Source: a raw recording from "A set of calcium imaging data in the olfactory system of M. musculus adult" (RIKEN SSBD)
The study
In vivo two-photon GCaMP imaging of sensory neurons, their axon terminals in olfactory bulb glomeruli, and mitral/tufted cells. The collection was made to compare activity during nasal airflow (natural breathing, artificial sniffing or continuous flow) and during odors at several dilutions.

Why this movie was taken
It is one trial of many, with increased nasal airflow as the stimulus (rates unknown) and no odor named. It was filmed in olfactory bulb glomeruli of a living mouse; the signal is inferred to be mitral/tufted cell dendrites. GCaMP variant and genotype are not given. Artificial sniffing is inferred at one cycle per 0.6 s. Stimulus times are not recorded; onset at about 43 s is inferred from sampled trials of the series. Both panels show the same 425 x 32 µm strip, 0.66 µm per pixel. Top: gray fluorescence, fixed contrast, lightly smoothed. Bottom: dF/F against the mean of 36-41 s, 4 µm blur: black no change, red +30%, yellow +80%, white +150% or more, blue -25%, cyan -50%. Frames are 0.086 s apart, each the mean of 2 scans, covering 36.0-63.9 s of a 70 s recording. No motion or bleaching correction; detector offset not subtracted. It may be uneventful.

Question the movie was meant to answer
Does calcium signal in the glomeruli change with nasal airflow, and if so where, when and in which direction?

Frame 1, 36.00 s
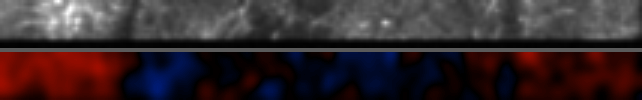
The strip crosses several glomeruli of the olfactory bulb, the neuropil balls where axons of sensory neurons sharing one odorant receptor excite the apical tufts of mitral and tufted cells. GCaMP, inferred to be in those tufts, brightens when spikes and synaptic input let calcium into the dendrites. Juxtaglomerular interneurons shape this output and can suppress it. In other work, many sensory neurons respond to air pressure as well as odor, so each sniff can drive glomeruli even in clean air. The experiment asks whether stronger airflow, probably starting near 43 s, raises or lowers tuft calcium, and whether glomeruli differ.

Now, before the presumed onset, the tufts are already unequally active. The glomerulus at one end, with the brightest tangle of dendrites, stands roughly 15% above its own 36-41 s mean, while its neighbour across a dark gap, perhaps a vessel or glomerular border, sits slightly below. The middle is patchy around baseline, and the far end is mildly raised. This fits glomeruli fluctuating separately at rest, possibly with the sniff cycle, although one frame cannot show rhythm. The end glomerulus's high raw fluorescence may reflect denser dendrites, more GCaMP or higher resting calcium.

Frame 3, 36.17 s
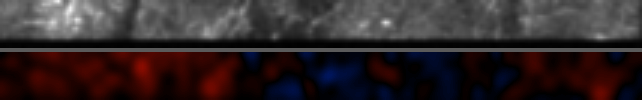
Two neighbouring glomeruli are changing in opposite directions, still well before the presumed airflow onset. Over 0.17 s the tufts of the bright end glomerulus lose much of their extra calcium signal, falling step by step from about 16% above baseline to about 6%. Meanwhile the neighbour across the dark gap goes from slightly below baseline, through a mixed state, to about 8% above it.

The end glomerulus is probably coming down from a brief burst of input, with calcium being cleared and GCaMP releasing it, while the neighbour is just being recruited. In other work, glomeruli fire at different phases of the sniff, and 0.17 s is about a quarter of the inferred 0.6 s cycle. A repeat would be needed to show that rhythm. The dendrites stay in place, so movement does not easily explain the broad fall, but the neighbour's rise is patchy and less certain. The middle stays near or below baseline and the far end mildly raised.

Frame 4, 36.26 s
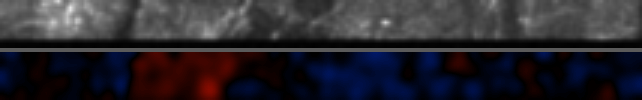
The neighbouring glomerulus now carries the activity alone, while the bright end glomerulus has finished its decline. The neighbour's tufts are raised together by roughly 5-10%, with a sharp edge at the dark gap, so its earlier patchy rise now looks like real recruitment. Tufts in one glomerulus share the same receptor input and are coupled, in other work, by gap junctions and glutamate spillover, which would explain why they rise as a unit.

The end glomerulus has gone from about 16% above its mean to at or slightly below it in 0.26 s. That is quick for GCaMP, so its input probably stopped abruptly; a small focus shift could add to the drop, but would not easily raise only the neighbour. The slight dips there and in the middle need not mean inhibition, because the reference mean itself includes active moments. The far end has also slipped back to about baseline. A staggered sniff-locked sequence remains possible, but no cycle has repeated yet.

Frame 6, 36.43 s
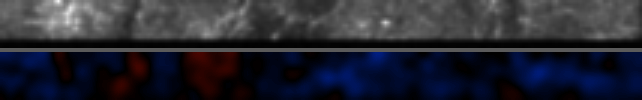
The neighbouring glomerulus is now losing its calcium signal too, so its recruitment was brief. Within 0.17 s, the part beside the dark gap falls from clearly raised to around or slightly below its mean. The tufts on the opposite side, around the oblique dendrites, stay perhaps 5% above theirs. Input has probably waned and calcium is being cleared. The uneven fall weakens my picture of these tufts acting strictly as a unit: the oblique processes may clear calcium more slowly, receive longer input, or belong to a different glomerulus.

The end glomerulus, middle and far end now mostly sit slightly below their 36-41 s means. This could be the trough between sniff-driven bursts, since such a mean includes peaks; inhibition by juxtaglomerular cells is possible but not needed. The end glomerulus passed its lowest point one frame ago, near 7% below its mean, and has begun to recover. If the 0.6 s rhythm drives these tufts, it should peak again at about 36.6 s, ahead of its neighbour.

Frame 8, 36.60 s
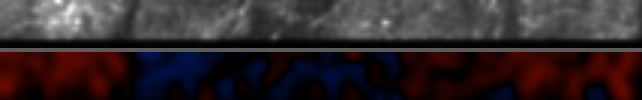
The end glomerulus has been recruited again about 0.6 s after its first burst, on the schedule a sniff-driven input predicts. Its tufts rise from slightly below their mean to about 8% above it, mostly within the first 0.09 s, so calcium probably entered with a fresh volley of sensory input. The far end climbs over the same two frames to about 7%, and the same two regions were raised at 36.00 s. The neighbour meanwhile slips below its mean, and its oblique dendrites lose their lingering signal, so they were only slower or later to decline. The middle stays mixed.

This return favours glomeruli taking turns within each sniff, at a phase set by their own input and local inhibition, over unrelated fluctuations. Two peaks, the second weaker, do not prove rhythm, and breathing-linked tissue movement could also repeat; however, the rise persists after a brief sideways shift has reversed. If the sequence holds, the neighbour should rise by about 36.8 s.

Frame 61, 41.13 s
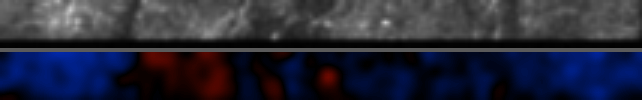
The glomeruli are still taking turns more than four seconds later, as expected before the presumed airflow onset. Over the latest cycle, the end glomerulus and far end climb together from below their means to about 5% above at 40.79-40.88 s, then drop to about 10% below. The neighbour beside the dark gap is recruited as they fall, at about 40.96 s, and remains raised by about 6% now. That peak comes about 4.2 s after the one at 36.60 s, close to seven 0.6 s cycles, and the order is unchanged. This strengthens sniff-locked input with a glomerulus-specific phase, although breathing-linked movement is not excluded. The end glomerulus's average over whole cycles has slipped by about 5 points since 36 s, while the others have hardly moved. Its resting drive may be falling slowly, or bleaching or focus drift may act most on its bright dendrites.

One small spot in the middle, about 10 µm across, behaves differently: it stays about 10-15% above its mean throughout this cycle but was not raised at 36.60 s. It may be a juxtaglomerular cell body or dendrite with longer-lasting calcium entry, though slow focus drift could also have brought a bright process into view.

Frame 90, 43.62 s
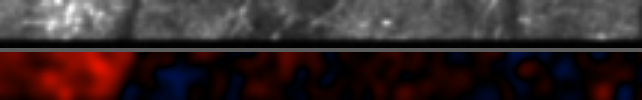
The end glomerulus has just been recruited abruptly, possibly its first response to stronger airflow. The cycle before looks ordinary: its tufts and the far end climb together to about 5% above their means at 43.19-43.27 s, on the 0.6 s timetable, then sink to 7-9% below by 43.53 s. Within the next 0.09 s the end glomerulus jumps to about 15% above its mean, with parts near 25%. This rising phase comes when the next sniff's volley is due, or at most a frame early, because its next peak is expected near 43.87 s. What differs is the steepness, about 24 points in one frame against about 10 in the previous resting rise.

The neighbour missed its usual turn between these volleys, and the middle and far end stay close to baseline, so the input seems glomerulus-specific. Faster air probably drives more of these sensory neurons, or drives them more synchronously, speeding calcium entry into their tufts. The size alone proves little, since this glomerulus reached a similar level at 36.00 s, and one frame cannot exclude a focus shift. The small middle spot has subsided, so its activity was transient.

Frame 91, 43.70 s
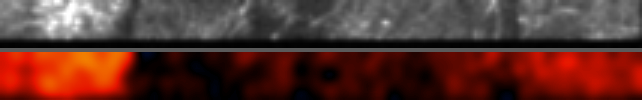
The end glomerulus is now responding beyond anything in the earlier resting cycles described, which makes a real airflow response more likely. In one further 0.09 s frame its tufts climb from about 15% to roughly 40% above their mean, with parts near 50%, against resting peaks of about 5-16%. Calcium is still entering faster than it is cleared, probably because stronger airflow recruits more of its sensory neurons, or makes them fire together.

The far end has joined one frame behind, rising from about baseline to roughly 20-25%, so the earlier idea of input confined to the end glomerulus was premature. At rest the two climb almost together, so this small delay may mean that the far end is recruited less readily. The neighbour stays near its mean right up to the dark gap, and the middle rises only slightly. With dendrites staying in place, this sharp boundary argues against a focus shift. The neighbour may be insensitive, inhibited or simply later in the cycle.

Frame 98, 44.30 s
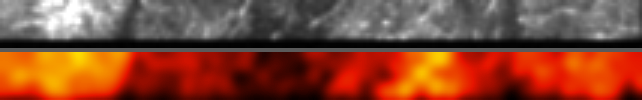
Stronger airflow now appears to drive all the glomeruli at different phases, so the neighbour was late rather than unresponsive. The end glomerulus peaks near 66% above its mean at 43.87 s and the far end at about 52%. As both decline, the neighbour climbs to about 34% by 44.04 s, then falls to roughly 21% now. This is the resting order, amplified.

A middle territory about 30-40 µm wide, barely raised at 43.70 s, climbs more slowly to about 60%, with parts above 70%, by 44.22 s and stays high. It is narrow for a whole glomerulus, so it is probably the edge of one, or a group of tufts, with later or longer input. Small hot spots at the strip's edge appear with a slight tissue shift and may be movement, but this broad, sustained rise is harder to explain that way.

The end glomerulus and far end are rising again, and the 43.87 s peak itself came 0.6 s after the last resting peak at 43.27 s. The rhythm has therefore kept both its period and its phase while its amplitude grew. Neither had returned to baseline, so calcium is probably carrying over between volleys.

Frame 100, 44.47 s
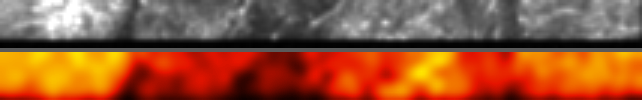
The second volley under stronger airflow has refilled the end glomerulus as strongly as the first, so sensory input is not visibly adapting yet. Its tufts climb from about 59% to 67% above their mean, mostly within the first 0.09 s, then level off. This comes 0.6 s after the 43.87 s peak, supporting an unchanged rhythm. The far end keeps climbing through both frames, from about 38% to 55%, slightly above its first peak.

The middle territory never dips between volleys, holding near 60-65%, so its calcium probably enters for longer or clears too slowly to follow each sniff. The dim zone beside the neighbour rises from about 10% to 17%, perhaps through sparse dendrites, juxtaglomerular processes or out-of-focus neuropil. The neighbour climbs from about 21% to 28%, and if its sequence holds it should peak near 44.64 s. The dendrites stay in place, so movement explains little of this broad rise.

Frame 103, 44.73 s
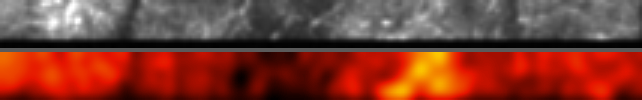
The driven glomeruli are now between volleys, so calcium is being cleared from most tufts faster than it enters. The end glomerulus falls from about 67% to 36% above its mean, and the far end from 55% to 26%, with its steepest loss after 44.56 s. Both remain above their resting troughs, consistent with carry-over or continuing weak input.

The neighbour does not make its predicted peak at 44.64 s: it holds about 28% at 44.47-44.56 s, then drops to about 21%. Its second response is therefore a little smaller and earlier than the first, nearly together with the end glomerulus, and its turn-taking is less clear than I suggested. Feedforward inhibition or early adaptation could explain this, but one cycle cannot decide. The dim zone also sinks back to about 10%.

The middle territory alone holds near 60-65%, now standing out sharply from its surroundings. Shared scattered light therefore explains little of its signal, and prolonged input or slow local clearance remains likelier. A brief hot spot at its edge at 44.64 s accompanies a tissue shift and is probably movement.

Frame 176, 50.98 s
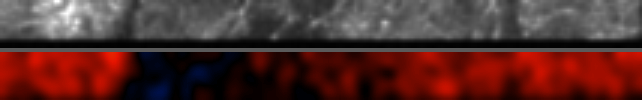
The glomeruli have largely lost their strong response over these six seconds but still follow each sniff, perhaps because sensory neurons adapted, local inhibition grew or the stronger airflow ended; its offset is unrecorded. Cycle by cycle, the end glomerulus's peaks shrink from 67% to 54%, 45% and 40%, then more slowly to 23% at 50.46 s, and the far end follows closely. Both return nearly to baseline by 50.81 s and are rising again now, so calcium clears between volleys without the earlier carry-over. The peaks still exceed the resting ones, so some extra drive remains. In odor experiments, glutamate input to the tufts also often adapts over repeated inhalations (PMC8059884).

The middle territory has dropped from about 60% to 15-25%, but not smoothly. It surges to 46% at 46.44 s and 38% at 48.75 s, each surge spanning more than one sniff, while the end glomerulus keeps its 0.6 s beat. Its tufts may therefore be driven partly by slow local bursting, as well as by the sniff. The neighbour loses its response first, within about three seconds, and otherwise sits near its mean, barely rising at 50.63 s. Its input may adapt faster, or juxtaglomerular cells may suppress it; slow focus drift or bleaching could contribute.

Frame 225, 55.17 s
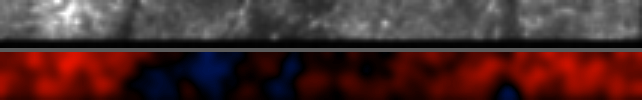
The end glomerulus and far end have stopped weakening and still answer each sniff at least as strongly as four seconds ago. Their peaks hold between about 23% and 30% throughout this interval, and in the latest cycle both peak together at about 30% above their means at 54.66 s, against 23% and 21% near 50.46 s. That gap of 4.2 s again fits seven 0.6 s cycles. They fall nearly to baseline by 55.00 s, then recover to roughly 18% now. Adaptation has therefore probably levelled off, leaving extra drive over resting peaks, although normal cycle-to-cycle variation could explain the small gain.

The middle territory makes one more slow surge, to about 35% at 52.35 s, out of step with the sniff clock, and is down to about 10-20% in the last cycle. The neighbour's turn is nearly lost: its tufts reach only about 7% at 54.91 s, still after the end glomerulus, and otherwise stay near their mean. Local inhibition or weaker input could cause this; bleaching alone is less likely while the end glomerulus keeps its peaks, but local focus drift remains possible.

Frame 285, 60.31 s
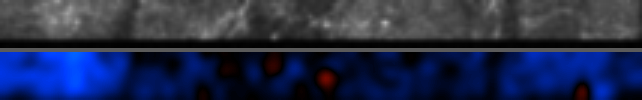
The end glomerulus has switched abruptly from extra drive to a state below rest, the clearest downward change so far. It makes its last full peak, 25%, at 55.26 s and a truncated one, 11%, at 55.77 s. It then falls from 10% above its mean to 14% below between 55.86 and 56.20 s, and to 23% below by 56.80 s. Its tufts no longer reach their 36-41 s mean, lying about 22-26% below it in the troughs and 12-16% below at their best. The high point near 60.05 s falls nine 0.6 s cycles after the 54.66 s peak, so sniff-locked input probably continues, at about half its resting size and on a lower calcium floor. The far end lets go later, still pulsing to 18% at 55.86 s and 10% at 56.45 s, then rippling between its mean and 10-13% below. The middle territory loses its extra signal over the same second, and the neighbour stays within a few percent of its mean.

The stronger airflow probably ended near 56 s: in a benzaldehyde trial of the same strip, glomeruli also change abruptly then, but upward. Fatigued sensory input or lingering local inhibition could hold this glomerulus down; in odor work, suppressed tuft calcium nearly always came with reduced glutamate input (PMC8059884), which favours the first. That makes my 50.98 s suggestion that the airflow had already stopped less likely. Uniform bleaching cannot explain such a sudden and unequal loss. Local focus drift could contribute, as small paired spots suggest slight tissue displacement.

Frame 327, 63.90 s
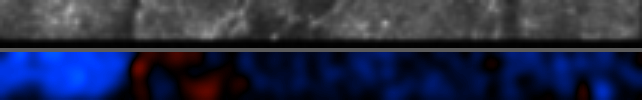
The glomeruli are still signalling weakly with each sniff, but the end glomerulus has not regained its resting calcium level. Its tufts go from about 23% below their mean at 63.39 s to roughly 14% below around 63.64 s, then sink again by 63.90 s. That high point is six 0.6 s cycles after the one at 60.05 s, so sensory input probably continues on a lowered floor. The far end follows the same course but climbs from about 15% below almost to its mean.

The neighbour's turn may be returning: its tufts stand about 3-4% above their mean as the end glomerulus sinks at 63.30-63.39 s, and about 2% above at 63.90 s, with patches near 10%. The thin raised rim at the dark gap persists all cycle, so it probably reflects tissue displacement.

Overall, stronger airflow probably raised calcium at glomerulus-specific phases, then gave way to adaptation and an uneven undershoot. Lingering inhibition or fatigued input could explain that undershoot. Focus drift and bleaching remain possible contributors, since the end glomerulus was already slipping before the airflow, and one trial cannot separate them.

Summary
Sensory axons excite mitral/tufted dendrites in each glomerulus, and GCaMP reports the calcium that enters. Before 43.6 s, the end glomerulus rises and falls every 0.60 s, usually to 5-10% above its mean. The far end rises with it, and the neighbour follows weakly about 0.2 s later, consistent with sniff-driven input at glomerulus-specific phases.

At 43.6-43.9 s the end glomerulus jumps to 66% and the far end to 52%, on the unchanged sniff schedule. The neighbour reaches 34% by 44.04 s, and the middle territory climbs to about 60% by 44.22 s. Most of the end glomerulus's decline comes in the first three seconds. A smaller rhythmic response, peaking at 23-30%, then persists from about 49 s until 55.3 s, probably through adaptation or growing local inhibition. The middle territory adds slow surges at 46.4, 48.8 and 52.4 s that do not follow the sniff clock.

Between 55.9 and 56.8 s the end glomerulus drops abruptly below rest, which probably marks the airflow's end. It stays about 19% below its mean to 63.9 s, still rippling, with no clear recovery.

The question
Partly. Calcium signal very probably changes with airflow. It rises from 43.6 s, near the inferred onset, most in the end glomerulus and middle territory, less at the far end, and least and later in the neighbour (43.62-44.30 s). It then weakens (50.98 s), holds at a lower level (55.17 s), and falls below rest in the end glomerulus from about 56 s (60.31 and 63.90 s). The far end falls a cycle later and dips less, and the neighbour stays near its mean.

The sharp steps make gradual bleaching or slow drift poor explanations for the changes themselves, and sideways tissue movement stays well below a micrometre. A benzaldehyde trial of the same strip also steps near 43.5 and 56 s, upward both times, which supports these as stimulus times. An airflow-linked focus shift remains possible. The end glomerulus was already about 4-5% below its mean just before onset, so its true undershoot is nearer 15%. Stimulus times, flow rates and repeats are missing, so neither cause nor rate dependence is settled. The signal's assignment to mitral/tufted dendrites is also inferred.

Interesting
1. The end glomerulus falls below rest in one abrupt step near 56 s, after troughs near baseline, and its sniff ripple shrinks to about half its resting size. Suppression or sensory fatigue may have built up during airflow and been masked by continuing drive; the same glomerulus rises, not falls, near 56 s in the benzaldehyde trial. I am confident of the drop, unsure of its cause. Vary airflow duration, record a calcium-independent fluorophore for focus, and block GABA receptors locally.

2. The middle territory stays near 60-65% between volleys at 44.22-44.73 s, while the end glomerulus dips, and later surges slowly off the sniff rhythm. Longer input, external tufted cell bursting or slow clearance could explain this. I am moderately confident, since similar borders and irregular surges appear in the benzaldehyde trial, though its identity is unknown. Image its sensory terminals and tufts together, using two indicators.

3. The neighbour follows the end glomerulus at rest and at onset, but its response is gone within about three seconds, with only a faint turn afterwards and a hint of return by 63.3 s. In the benzaldehyde trial it also fades sooner than the end glomerulus. It may be selectively inhibited, or its sensory neurons may adapt quickly. I am moderately confident of the fast loss, less so of the turn-taking. Average many sniff-aligned trials, and silence juxtaglomerular interneurons.

